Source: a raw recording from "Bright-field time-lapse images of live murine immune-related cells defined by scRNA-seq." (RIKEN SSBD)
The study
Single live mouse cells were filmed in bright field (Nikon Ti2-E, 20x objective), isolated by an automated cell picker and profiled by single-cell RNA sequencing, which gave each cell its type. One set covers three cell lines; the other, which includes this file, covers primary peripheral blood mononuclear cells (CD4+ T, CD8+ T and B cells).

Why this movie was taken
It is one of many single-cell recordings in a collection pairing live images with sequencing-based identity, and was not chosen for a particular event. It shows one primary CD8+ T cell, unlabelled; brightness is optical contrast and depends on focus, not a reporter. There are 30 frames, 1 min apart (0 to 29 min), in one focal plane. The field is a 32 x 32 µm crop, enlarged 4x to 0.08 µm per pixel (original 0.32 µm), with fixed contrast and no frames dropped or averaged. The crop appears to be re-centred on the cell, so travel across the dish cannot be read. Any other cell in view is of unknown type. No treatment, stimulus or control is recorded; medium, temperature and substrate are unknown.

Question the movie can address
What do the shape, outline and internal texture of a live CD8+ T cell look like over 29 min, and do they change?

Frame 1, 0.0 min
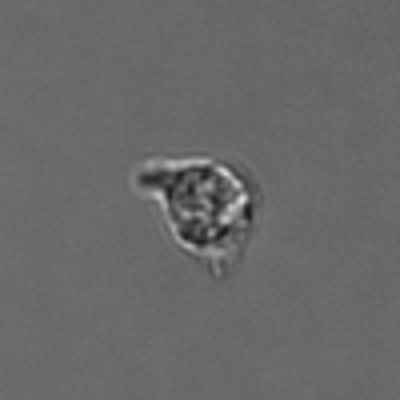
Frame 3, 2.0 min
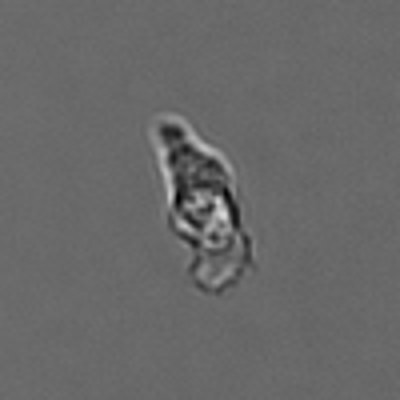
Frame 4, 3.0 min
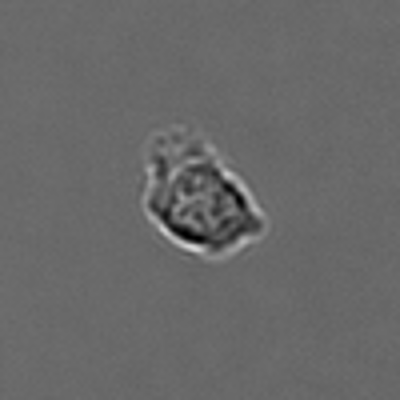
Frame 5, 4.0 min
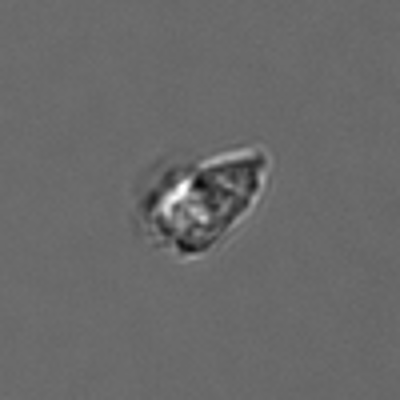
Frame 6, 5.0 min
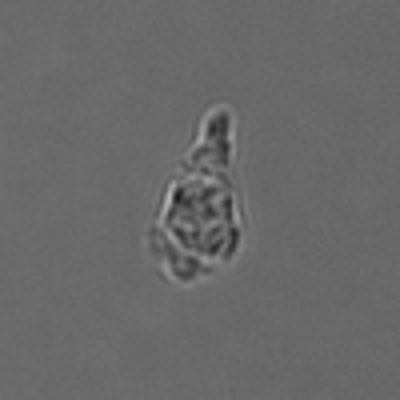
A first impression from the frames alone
A blood CD8+ T cell with no recorded stimulus behaves like an activated migrating cell. It shows lamellae, a uropod and apparent speed near 15 µm/min throughout, whereas another CD8+ cell from the same plate stays nearly round. Known biology links strong crawling on a dish to integrin engagement, chemokine or serum, and activation or memory state. Because each cell was sequenced, its shape could report a transcriptional subset; that link is inference from two cells.

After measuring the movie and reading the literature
A crawling killer T cell, perhaps partly carried
One mouse blood CD8+ T cell of four filmed is persistently polarised and steers its own movement, but some of its apparent 15 µm/min may be a drift like the one that seems to carry a round cell in a straight line, and whether it is an activated cell was not tested.

Two tests the claim needs cannot be run. Activation needs this cell's transcriptome, which is not supplied. Its own speed needs a drift reference in its own field, which does not exist. Everything below concerns shape and movement in six movies, four of CD8+ cells. 

The morphology is real. p8_91 is elongated in 29 of 30 frames and changes outline each minute, while p8_17 is a near-circle. But two cells are not two classes. Four of five other cells, including CD4+ p5_20 and B cell p1_23, polarise at times, so p8_91 is the motile end of a small range: 1 of 4 CD8+ cells. 

The crop follows the cell, yet its travel can be read from the faint background, whose shift is recovered well above a cross-movie null and in agreement with a faint particle. Exact closure could be tested in only 8 of 28 pairs for this fast cell. Median speed is 15.8 µm/min, so the first reader's figure was right, though one step is nearly nil. 

The control matters. The round cell also travels, 7.1 µm/min in an almost straight line, while a neighbour stays fixed to the background. Five of six mean vectors fall in one quadrant, one of them from a few steps only. Passive drift of loosely held cells is the simplest reading; its cause, and whether it acts on p8_91, are untested. If it does, about 10 µm/min remains. 

Is p8_91 merely carried? Along the drift this cannot be decided: its front faces downstream in 27 of 30 frames. Across the drift it can. Sideways steps follow the front (r=0.60 with the axis before the step, 0.72 after), and tracking the rear knob itself gives 0.83 and 0.39. After mean removal 19 and 20 of 28 steps point frontwards, so 8 to 9 do not, and the effect drops to 16 of 26 without two outlying steps, still above nearly all circular shifts. The knob was marked by eye, unblinded; an automatic axis agreed more weakly. 

Re-centring, enlargement and fixed contrast could not produce these shapes: the same processing leaves p8_17 round. Focus changes do alter brightness and some outlines, and one-minute sampling hides faster shape changes. Re-centring itself is why raw speed is invisible. 

Activation does not follow. Naive human CD4+ T cells given CCL21 crawl at 14 µm/min (PMC10562802). Chemokine, serum, adhesion or recovery from isolation could each produce p8_91. A link between spontaneous CD8+ migration and a cytotoxic transcriptome is already published for human cells. The source paper could not be opened. What is useful is practical: tracks can be restored from re-centred crops, and a motility score from this dataset should check for shared drift before it is compared with genes.

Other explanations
1. Pure passive drift of a deforming cell: about 5%. For: front lies within 60 degrees of the drift in 27/30 frames and 27/28 confident steps go downstream, so the along-drift part cannot be separated. Against: across-drift steps follow the front, also when the rear knob is tracked instead of the outline. 
2. Stage drift or camera-fixed background: about 5% as the whole explanation. For: p8_17 and p8_69 share a background (C 0.81, ratio 4.0), row steps of p8_91 and p8_69 correlate at 0.50, and a camera-fixed pattern is not formally excluded. Against: p8_17 and p8_69 steps correlate at only 0.08 and 0.07 (if filmed together), p1_23 stays put, and p8_17's neighbour does not travel with it. 
3. No drift on p8_91, all travel its own: about 35%. For: its field matches neither plate-8 neighbour. Against: 28/29 steps point the same way as the p8_17 drift. 
4. Activated, effector or memory state: about 25% (overlaps the best explanation). For: persistent crawling in 1 of 4 CD8+ cells only; segmented area 75.7 against 56.7-69.1 µm2, which spreading, focus and mask dilation explain equally well. Against: nothing decisive; chemokine alone suffices in naive cells. 
5. Local surface, dish region or time since isolation: about 30% as a contributor. p8_17 and p8_69 share a field yet differ in shape; p8_91 is elsewhere. 
6. Chemokinetic or flow-guided downstream migration: about 15%, not separable without flow control.

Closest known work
Nearest: PMC10562802 (passages read): naive human CD4+ T cells polarise and migrate with CCL21 even without adhesion; adherent crawling 14.2, non-adherent 6.2 µm/min; the authors note that residual drift washes weakly adherent cells away. Same: speed range, polarised versus round, drift problem. Differs: human CD4+, known chemokine. Left as new: only that 1 of 4 mouse blood CD8+ cells with no recorded stimulus crawls persistently, which is an instance and not a finding. 
PMC12209751 (passages read): blood CD8+ T cells migrating without chemokine are enriched in terminally differentiated cells with a cytotoxic transcriptome, more numerous in patients and also found in healthy donors. Differs: human, transwell, bulk RNA-seq. 
PMC7237209 (passages read): persistent cell-to-cell T-cell speed differences with actin-nucleation gene covariation in zebrafish; states that directly linking trajectory to profile was not yet feasible. 
PMC2845813 (passages read): mouse primary T cells at 13-15 µm/min towards SDF-1. 
PMC6305572 and PMC7655825 (not opened, listed): SCOPE-seq, linking imaging to scRNA-seq. 
PMC11081631 (passages read): same type of picking system, cells in PBS on PrimeSurface dishes, human RPE cells; conditions here may differ.

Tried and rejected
Automatic shape skewness as a polarity axis: flipped in several frames (11, 13, 15, 16, 21, 25), n=16, p=0.10 at step start and 0.013 at step end after mean removal; replaced by the hand-marked knob, which is unblinded. The same automatic test in p8_69 (n=7, p 0.01-0.15) and p5_20 (n=7, p 0.06-0.49) is inconclusive. High-pass background correlation failed on fast p8_91 steps (ratio above 1.3 in 18/29); a smoother band gave 28/29. Step 20-21 is ambiguous and was dropped from the polarity tests; including it had inflated across-drift rms to 7.3, now 6.9. Random shuffles ignore time correlation, so circular shifts were added. Outline change could fake movement towards the lamella at step end; crop-only displacement and knob tracking were therefore tested and keep the effect, though the knob with the end axis is weakest (cosine 0.20, 2/27 shifts as high). Matching p8_91's background to the other plate-8 movies: no match. Crops of p8_17 and p8_69 never contain each other, so simultaneity could not be confirmed.

